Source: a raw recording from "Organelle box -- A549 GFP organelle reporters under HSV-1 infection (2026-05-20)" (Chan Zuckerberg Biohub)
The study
Live A549 human lung adenocarcinoma cells, each well carrying one GFP-tagged organelle marker (eight markers in all), were left uninfected or given mCherry-tagged herpes simplex virus 1 (HSV-1) at MOI 3 and imaged by spinning-disk confocal every 3 h.

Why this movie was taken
It is one of 16 infected fields from well C5 with the RAB11A marker; well D5 supplies 9 uninfected fields. The collection records organelles alongside infection; this field was not chosen for what it shows. Top left: GFP-RAB11A (recycling endosomes), maximum projection that may not span the full cell depth. Top right: label-free phase reconstructed from brightfield, one plane. Bottom left: viral mCherry, which fills infected cells, one plane. Bottom right: Hoechst (DNA), one plane. There are 8 frames, at 0, 3, 6, 9, 12, 15, 18 and 21 h after virus addition; 0.349 µm per pixel. Contrast is fixed, fluorescence is shown with gamma 0.7, and the brightest parts can saturate. Bleaching, drift and focus are uncorrected. Cells can move, divide or detach unseen between frames; fields of one well may overlap and are not independent replicates.

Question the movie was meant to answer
Do the RAB11A signal, cell shape, nuclear DNA stain and viral mCherry change over 21 h after virus addition, and if so when and in which cells?

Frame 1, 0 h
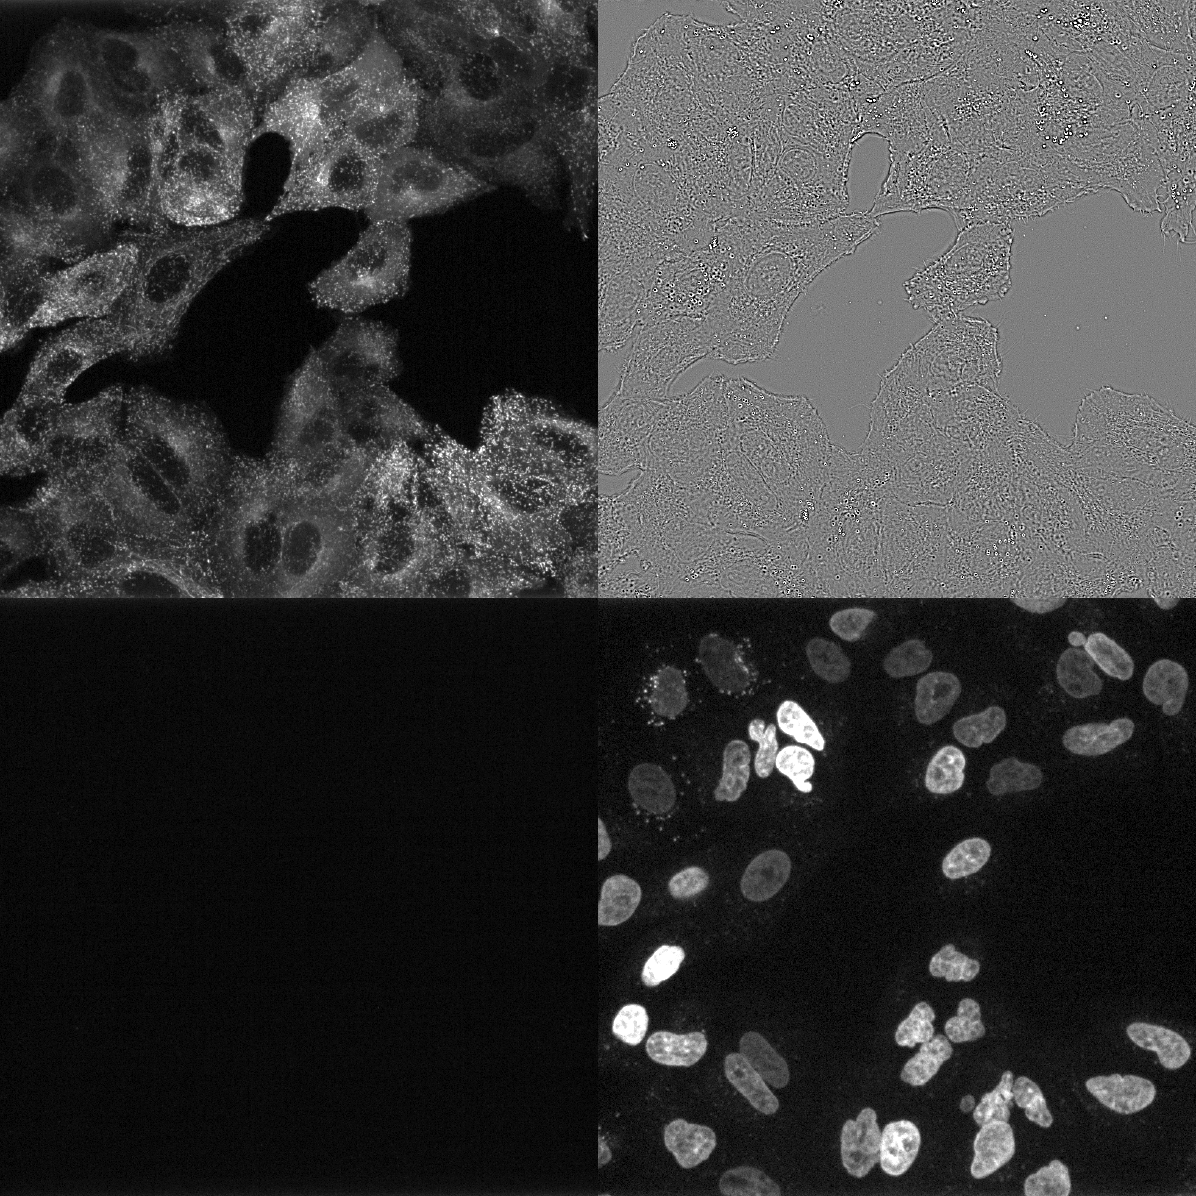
These A549 cells are an uneven epithelial sheet of flat, tightly joined cells, still open at several cell-free gaps. RAB11A, a small GTPase, cycles between a soluble form and a form bound to recycling endosomes, from which motors and tethers return receptors and adhesion proteins to the plasma membrane. GFP-RAB11A fits that picture: discrete puncta lie over a diffuse cytoplasmic haze, and nuclei are largely excluded. Cells differ strongly in brightness and in how punctate they are, probably through unequal expression, so each cell is best compared with itself later.

HSV-1 delivers its DNA to the nucleus, expresses its genes in a cascade and builds capsids there; capsids then acquire their final envelope from cytoplasmic membranes. Other work implicates endocytic and recycling membranes in that step, so the experiment asks whether this compartment changes as infection proceeds.

At 0 h no viral mCherry is detectable, as expected before viral gene expression; virus may already be bound or entering unseen. Cells remain spread with intact borders, and Hoechst shows mostly smooth oval nuclei, some lobed or with small satellite bodies, typical of an aneuploid cancer line. Several very bright nuclei and perinuclear Hoechst specks in a few cells therefore predate detectable infection, and should not later be credited to virus.

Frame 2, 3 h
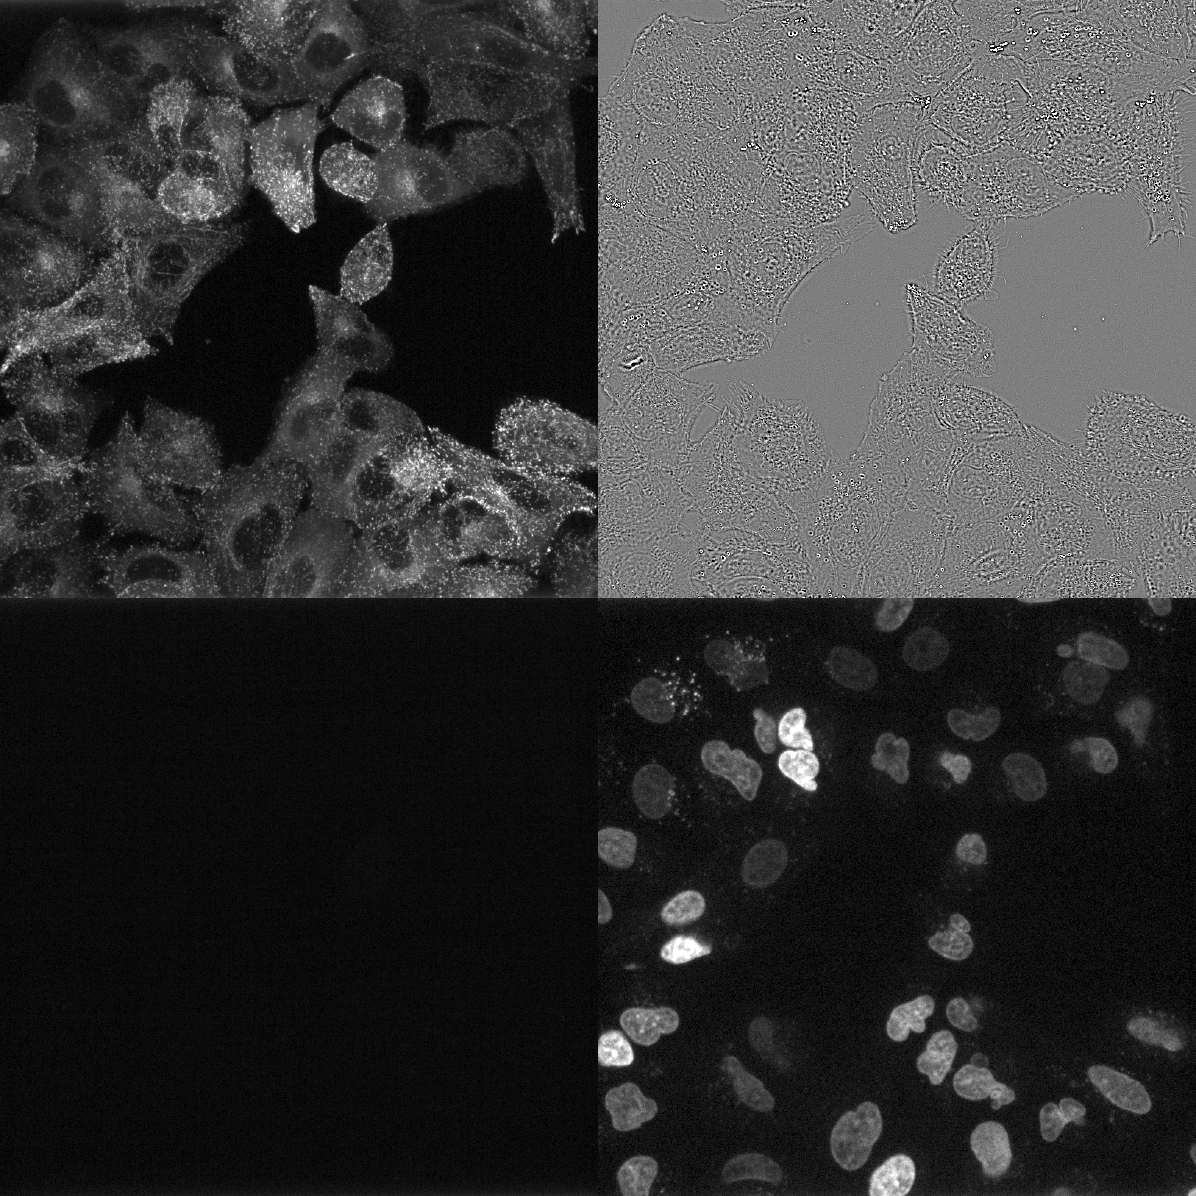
The A549 sheet is remodelling its edges and contacts just as the first viral gene expression appears. The cell bridging the two halves of the sheet already carries a faint, even mCherry signal, barely above background and without puncta; no other cell is clearly detectable. That cell has also gone from broad to compact and teardrop-shaped, with a smaller nuclear profile, and its neighbour is now pointed. Others show spiky margins, probably retraction fibres, yet cells have also moved into the small enclosed hole above, so cover falls only from about 77 to 74% of the field. Uninfected fields gain cover over the same 3 h, which hints at an effect of infection, but the change is small enough for migration or handling stress to explain it too.

RAB11A remains punctate, but in several cells it now concentrates beside the nucleus, consistent with a pericentrosomal recycling compartment; uninfected cells show similar perinuclear haze, and cell thickening could add to it in projection. Nuclei stay intact, without a shared change in chromatin pattern. Many are dimmer in Hoechst, as in uninfected fields, so dye loss, bleaching or focus is likelier than DNA loss. Perinuclear specks persist in the same upper-left cells, now bunched to one side.

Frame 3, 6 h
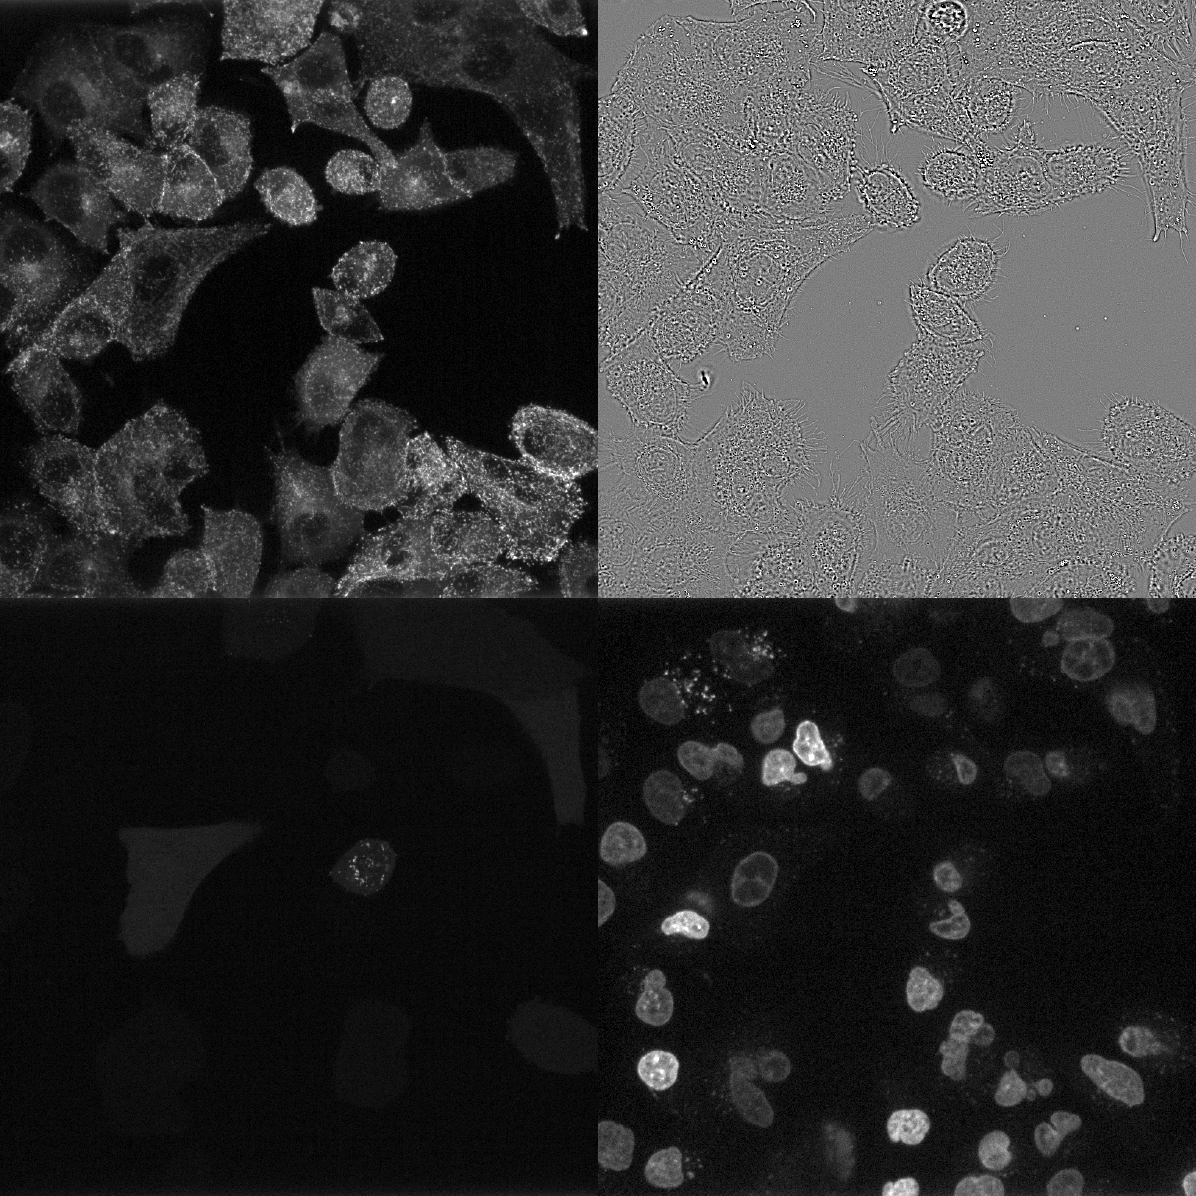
Viral gene expression has become detectable in a minority of cells, and in two it coincides with reorganised chromatin. Diffuse mCherry fills the large triangular cell at the gap, the broad spread cell at upper right and, more strongly and with a sharp step between them, its neighbour with the long process; several others are fainter. The triangular cell's nucleus was evenly stained at 3 h; its Hoechst signal is now a rim with a cross-band around dim interiors, and a nucleus in the broad upper-right cell looks similar. In other work, HSV-1 replication compartments expand and push host chromatin to the nuclear edge (PMC6832731), the likely cause here. The compact bridging cell, faintly and evenly positive at 3 h, now has bright mCherry puncta on top of a diffuse signal as strong as the triangular cell's. Its puncta therefore follow its own expression, and may be reporter aggregates, concentrated viral product or endolysosomal material.

Contraction has spread: gaps widen, cells round up and retraction fibres fringe many margins, leaving about 64% of the field covered. Uninfected fields keep filling their gaps over the same hours, so infection or its inoculum is a likelier cause than imaging stress. Cell by cell it does not track mCherry, since the triangular and broad cells remain spread while several rounded ones show little or none; early infection below detection could explain this.

RAB11A stays punctate, without a shift shared by mCherry-positive cells; rounding probably brightens some by thickening them.

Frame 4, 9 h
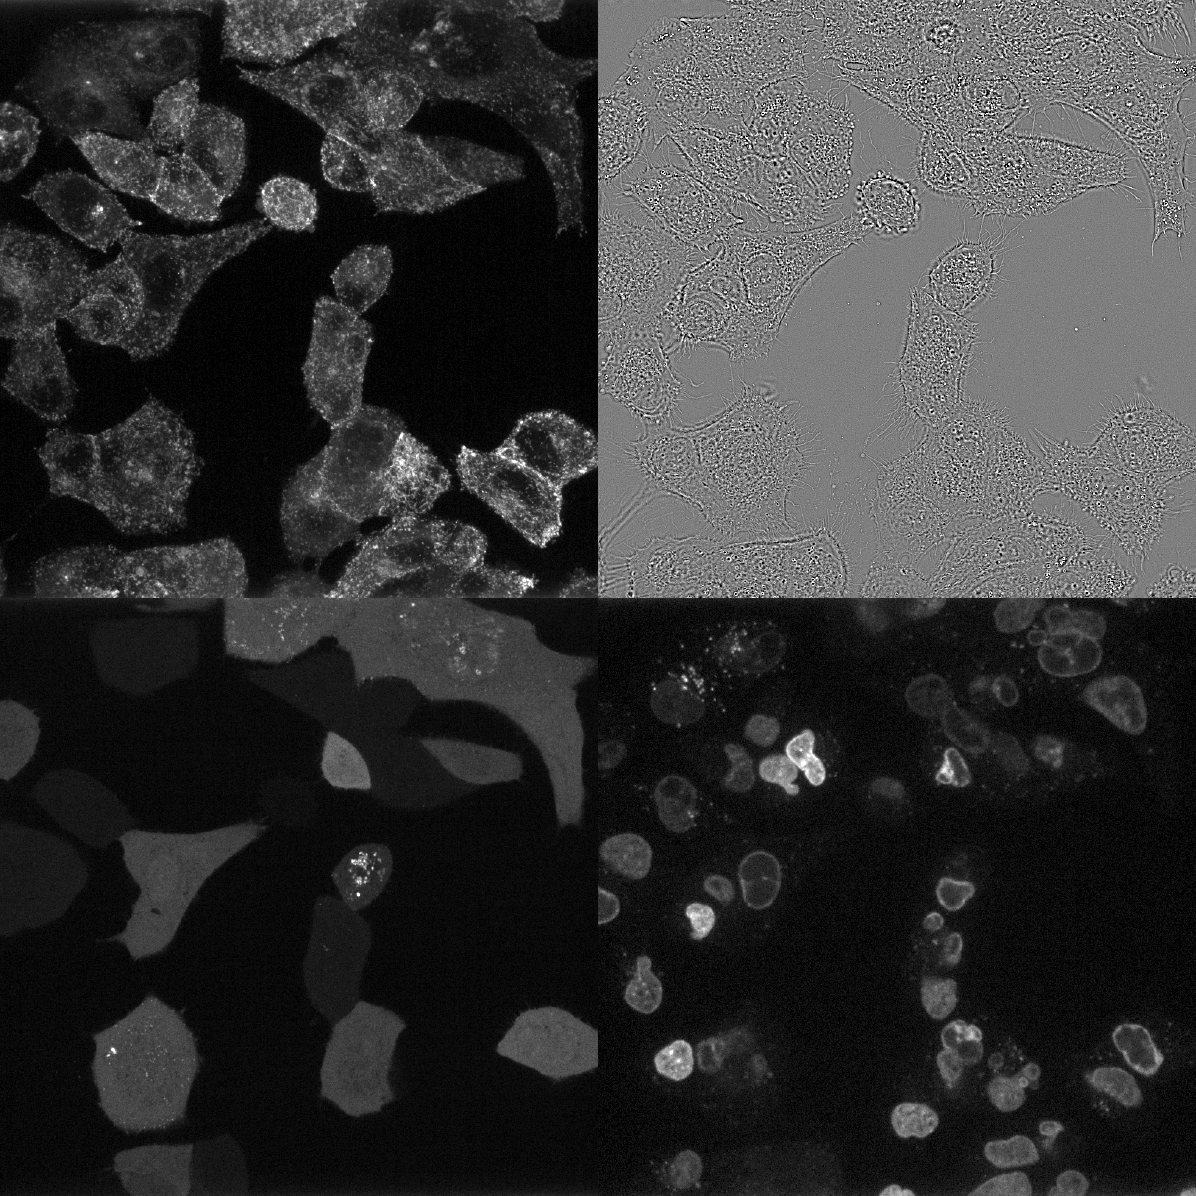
HSV-1 gene expression has moved from a minority event to a widespread one, at very different rates between adjoining cells. Diffuse mCherry has risen strongly in the triangular cell and the upper-right cells and now fills somewhat over half the sheet, some neighbours only faintly, probably reflecting unequal virus dose or timing of entry. In the upper-left pair it fills one cell and stops sharply at the other, which is still at background. Puncta have brightened in the compact bridging cell and appeared in others, including over a nucleus of the broad cell; reporter aggregates or assembly sites are possible.

Chromatin reorganisation is following: the bridging cell, the bright small cell at upper right and the bright cell at the right edge now have Hoechst-rimmed nuclei with dim interiors, like the triangular cell, which fits expanding replication compartments.

Contraction is partly reversible in single cells, though overall cover still falls. Rounded cells at upper right have flattened again, one while gaining strong mCherry, whereas the fully rounded cell at the gap has almost none. Below the bridging cell, the two cells that were separate at 6 h now share one outline, with both nuclei retained and mCherry level along its whole length. That favours fusion over simple overlap, though equal expression in two closely joined cells is not excluded. RAB11A stays punctate, without a consistent infection-linked shift.

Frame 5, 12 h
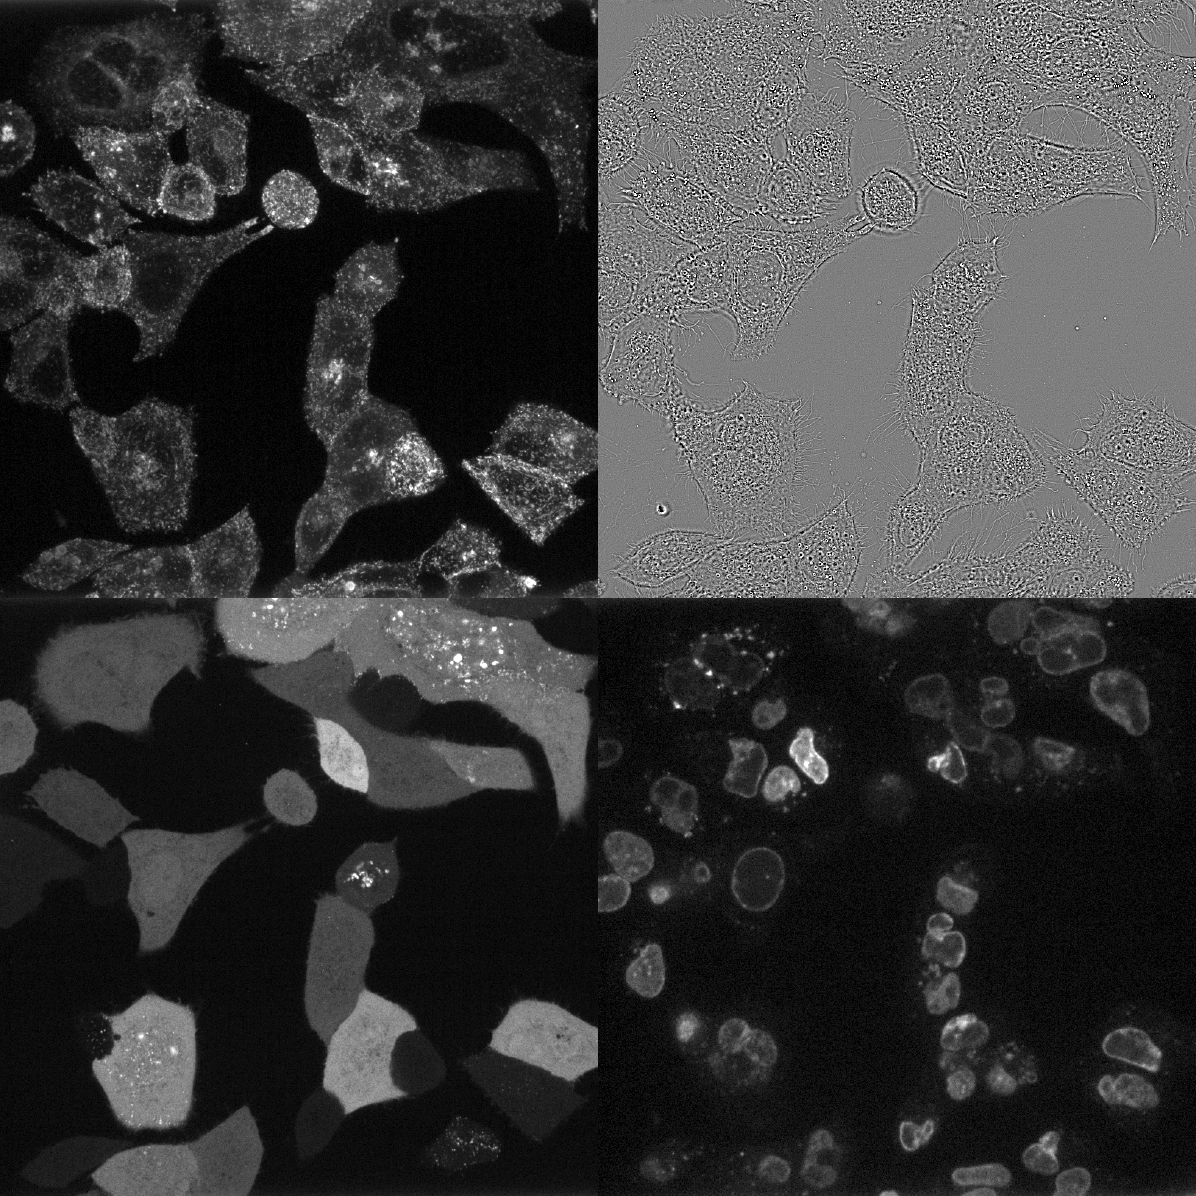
Viral gene expression is still accelerating, and two neighbouring cells now appear to share one cytoplasm. At upper left, where mCherry filled one cell and stopped sharply at its neighbour 3 h ago, the signal is now equal throughout a single outline with the two nuclei drawn side by side. Cell-cell fusion explains this better than two cells reaching the same level separately, though no membrane marker shows it. Elsewhere mCherry has risen in most positive cells and now clearly fills the rounded cell at the gap, which rounded before its reporter was visible.

mCherry bodies have multiplied and enlarged in the broad upper-right cell and lower-left cell, probably aggregates or concentrated viral product. Two other cells have puncta with little diffuse signal, perhaps internalised material. The elongated cell under the bridging cell keeps an even signal and two nuclei, with sharp mCherry steps against its neighbours, so any fusion is confined within its outline.

The triangular cell's nucleus has lost its cross-band, leaving one Hoechst rim, as if replication compartments had merged, and its profile has grown from about 270 to 360 µm². A cell just below the upper-left one also has a rimmed, dim-centred nucleus, yet no mCherry above background: it is probably infected, so lack of reporter does not mean lack of infection.

RAB11A now gathers into juxtanuclear clusters in several mCherry-positive cells, including the elongated one. Virus-driven recruitment toward assembly sites is possible, but perinuclear clustering at 3 h preceded reporter in most cells.

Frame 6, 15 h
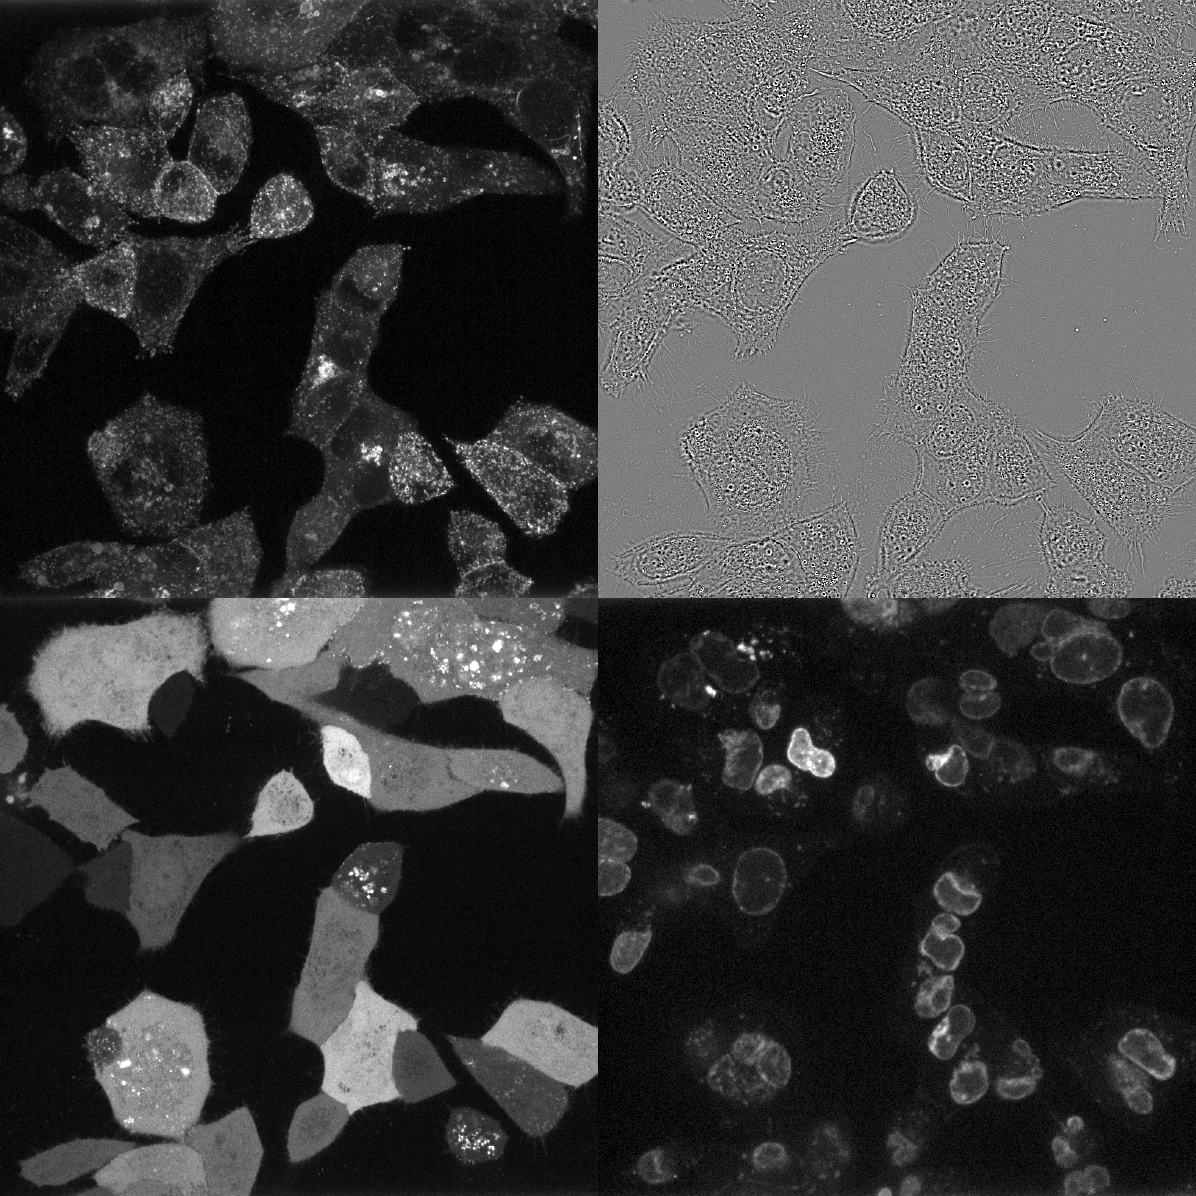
HSV-1 expression is still spreading through the sheet, but cells no longer rise together. mCherry climbs steeply in the upper-left cell, the elongated cell and the formerly rounded cell, which has partly re-spread while brightening, so its rounding was not terminal. The triangular cell, an early leader, has reached a plateau, as if synthesis now only balances loss and bleaching, while its nucleus goes on enlarging to about 400 µm². Other work also finds HSV-1-infected nuclei swelling as replication compartments expand (PMC6832731).

Both puncta-dominated cells now show more diffuse mCherry, making expression of their own likelier than uptake alone. Small mCherry-excluding spots, probably vacuoles, are more evident in several bright cells.

Hoechst-rimmed, dim-centred nuclei stand out along the elongated cell and the bright cell below, consistent with expanding replication compartments. There, RAB11A has condensed into brighter juxtanuclear clusters, while the weakly labelled neighbour keeps scattered puncta. At far upper right, the cell with the long process gains thin curved RAB11A lines beside its nucleus and along its edge, possibly tubulated or flattened endosomes. Recruitment toward assembly sites is possible, but the re-spreading cell is bright in mCherry with dispersed RAB11A, so clustering does not simply follow reporter level.

